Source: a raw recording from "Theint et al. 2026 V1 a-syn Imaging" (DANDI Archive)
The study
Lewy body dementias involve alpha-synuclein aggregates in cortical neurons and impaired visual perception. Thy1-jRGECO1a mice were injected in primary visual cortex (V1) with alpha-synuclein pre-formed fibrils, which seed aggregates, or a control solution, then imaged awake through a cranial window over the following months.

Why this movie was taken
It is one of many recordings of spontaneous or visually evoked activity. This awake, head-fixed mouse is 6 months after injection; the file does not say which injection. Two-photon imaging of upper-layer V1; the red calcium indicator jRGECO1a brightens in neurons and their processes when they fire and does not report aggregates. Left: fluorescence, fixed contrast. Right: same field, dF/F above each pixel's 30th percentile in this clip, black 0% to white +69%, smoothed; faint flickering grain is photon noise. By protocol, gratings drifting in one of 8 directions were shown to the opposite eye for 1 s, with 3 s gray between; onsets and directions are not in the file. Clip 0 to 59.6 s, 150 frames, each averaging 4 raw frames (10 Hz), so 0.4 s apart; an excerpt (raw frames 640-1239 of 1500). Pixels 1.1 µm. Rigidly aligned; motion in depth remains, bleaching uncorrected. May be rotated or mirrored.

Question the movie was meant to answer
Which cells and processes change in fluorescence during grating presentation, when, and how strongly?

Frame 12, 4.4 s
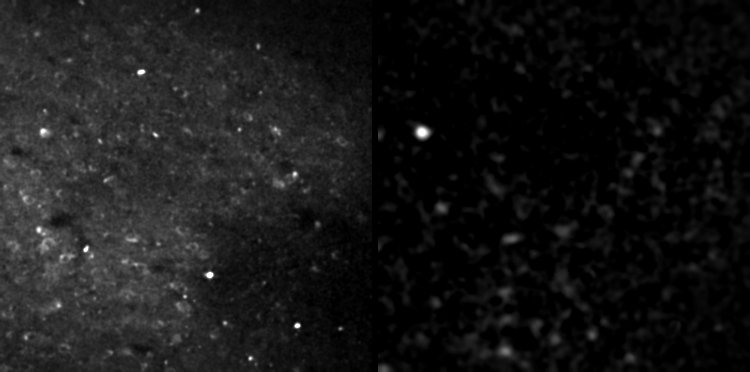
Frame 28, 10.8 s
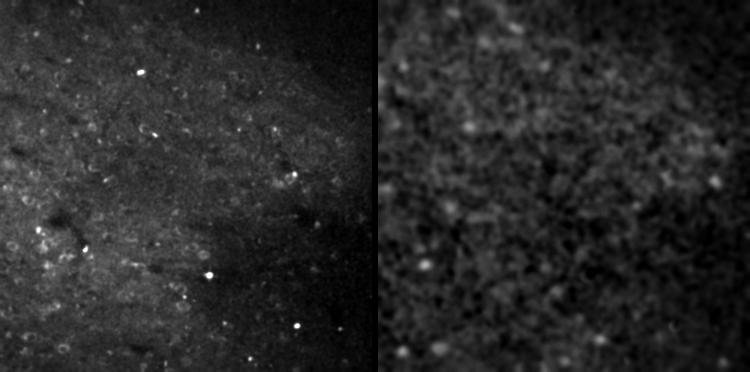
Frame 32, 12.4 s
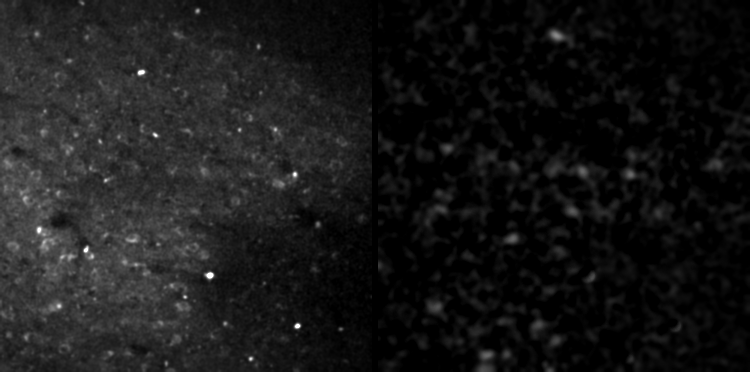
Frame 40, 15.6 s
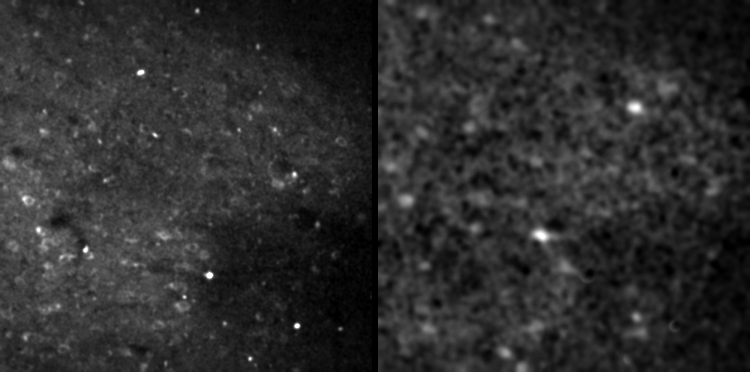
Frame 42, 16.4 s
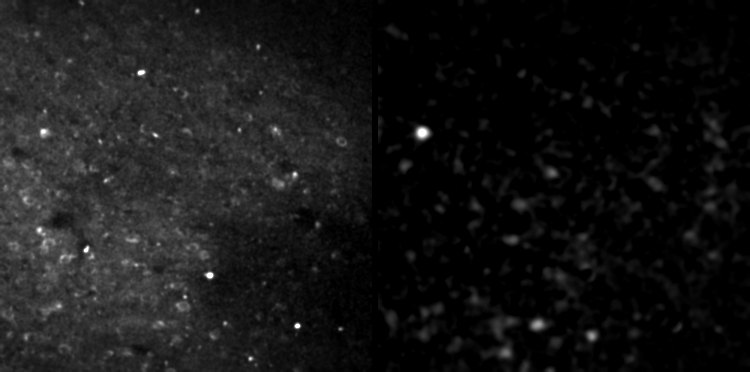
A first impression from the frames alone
One neuron fires only as shared activity collapses, possibly an offset or delayed response. In the frames this soma is bright while almost everything else is dark (4.4, 16.4, 20.4, 36.4 and 52.4 s), always just after the neuropil peak and at no other phase. It does so even at 36.0 s, when the shared rise came early and its expected peak was only a weak plateau, so it follows the external clock rather than the population burst. Neighbours do not brighten consistently with it and rings stay sharp, so it is not a depth effect. The 36.4 and 52.4 s bursts look weaker than the saturated early ones, so it may also adapt. Whether it responds to offset, responds slowly, or is released from inhibition is inference.

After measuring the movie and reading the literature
Neuron responds late but within ordinary visual window
In one mouse watching moving stripes every four seconds, one brain cell lit up on 7 of 14 repeats, just after the surrounding tissue peaked, but 14 other detected spots peaked in the same part of the cycle, and the recording cannot show whether the cell answered the stripes or their disappearance.

What cannot be known comes first. The file has no stimulus log, so whether this neuron answers the grating or its disappearance is untested.

What is seen is one cell near the left edge that fired on 7 of 14 grating repeats, at about 4, 16, 20, 36, 40, 48 and 52 s. All six events above 5 SD fall in the same two frames of the four-second cycle. The first reader missed two bursts. The clock is the stimulus: 60 of 113 detected sites repeat every 10 frames, none or one does at neighbouring periods, and locking is absent in three of three spontaneous movies. It repeats in one of two other grating movies; the other had only four sites.

The cell is late. Its half-rise comes at the multiple of four seconds in 6 of 6 events, whereas 29 of 47 large events of other main-lobe sites rise one frame earlier. On the 36 s trial it kept to the clock although the shared rise came early. However, it starts while the neuropil is still raised, and 14 other sites peak in the same two frames. Its lag of 0.54 s is second of 36 sites and the longest of the 20 strong ones, in a distribution that one Gaussian fits better than two. It is the late tail, not a shown separate class.

Its choice of trials looks like stimulus selectivity. Among 35 other sites, the trials on which this cell fired resemble one another more than they resemble the rest (p 0.005 to 0.018). That these trials share a direction is inference, and seven of 14 is many for narrow tuning.

Several things weaken the finding. Averaging four raw frames puts bin edges at the same phase in every cycle, so the true lag may be much shorter than 0.4 s. Sharpness dipped during the two largest bursts, at 4 and 16 s, but not at 20, 36, 48 or 52 s, and neighbours did not brighten. Only 600 of 1500 raw frames are seen. Adaptation is unsupported, because amplitudes do not fall steadily and the first two are clipped.

An offset response remains possible (about 28%), chiefly because 17 sites peak just before the main lobe and this cell is so late. Release from inhibition has less support: trial amplitude does not follow the neuropil (r = 0.03).

The nearest opened paper, PMC6181368, describes grating responses at the drift frequency with fast decay in this mouse line. PMC4537103 calls the V1 offset response well known. The source preprint could not be opened. Most likely this is an ordinary selective visual neuron with a late response, leaving nothing new beyond one example.

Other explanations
1. True OFF (offset) response, ~0.28. For: 6 of 6 half-rises come after the frame in which most other large events rise; 17 locked sites peak at phase 2.8-3.2 s, before the main lobe, and could be an ON lobe about 1 s before offset. Against: 36 main-lobe sites and the neuropil peak would then be largely offset events; mouse 323 shows a single ~1.2 s lobe; the earlier lobe may be between-stimulus activity or a background-correction effect. Needs an onset log.
2. Rebound or release from inhibition, ~0.05. For: it fires as neuropil falls. Against: it starts while neuropil is raised, r = 0.03 with neuropil size, and fired at 36 s after an earlier rise. Inhibition is not measured.
3. Indicator lag, fixed 0.4 s binning or neuropil over-subtraction, ~0.05. Binning at fixed phase can enlarge a short lag; over-correction can delay peaks (PMC5519560). Against: uncorrected peaks are the same, other cells with the same indicator and bins rise earlier, and the lag survives a rough decay correction.
4. Motion or focus artefact, ~0.02. For: sharpness dips at the two largest bursts. Against: none at 20, 36, 48, 52 s; in-plane shift at most 0.4 px; neighbours unchanged.
5. Chance coincidence with the clock, <0.01: no locking at other periods.

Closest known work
Nearest opened: PMC6181368 (passages): same indicator line, gratings drifting in 8 directions, V1 layer 2/3; responsive neurons, with a peak at the 1 Hz drift frequency in the median spectrum, half-decay 110-180 ms. Differs: anaesthetised, 29 Hz, and the passages read give no latency or offset data. Left as new: only one late cell in one awake mouse, with no new principle.
PMC4537103 (opened in part): awake mouse V1 late responses to grating flashes, peaking about 0.4-2.0 s and orientation-selective; it calls the OFF response well known. Differs: no evident late activity for flashes above 200 ms, so a 1 s grating is not the same case.
PMC5519560 (passages): neuropil against somata in mouse V1, neuropil more reliable; over-correction prolongs peak delays. Differs: 600 ms stimuli, other indicators.
PMC11039481 (abstract only): V1 tracks grating spatial phase; delayed responses to illusory gratings. Different stimulus.
PMC8643497 (passages): cortical imaging after striatal alpha-synuclein seeding; no grating result in the passages found.

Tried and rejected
High-pass spatial filtering gave 107 of 264 locked sites but subtracts moving neuropil and can create false phase lobes; replaced by regression on local neuropil (60 of 113). Of those 60, 24 outside the main lobe are not in the lag ranking. Adaptation: unsupported. Neuropil size predicting the response: r = 0.03. A separate late class: not supported by the mixture fit, with little power. Rough decay correction (0.36 retained per frame, my choice) did not remove the lag. Naming the preferred direction: impossible without a log. My first draft said sharpness did not drop at 16 s; a check shows that it did, and this is corrected.

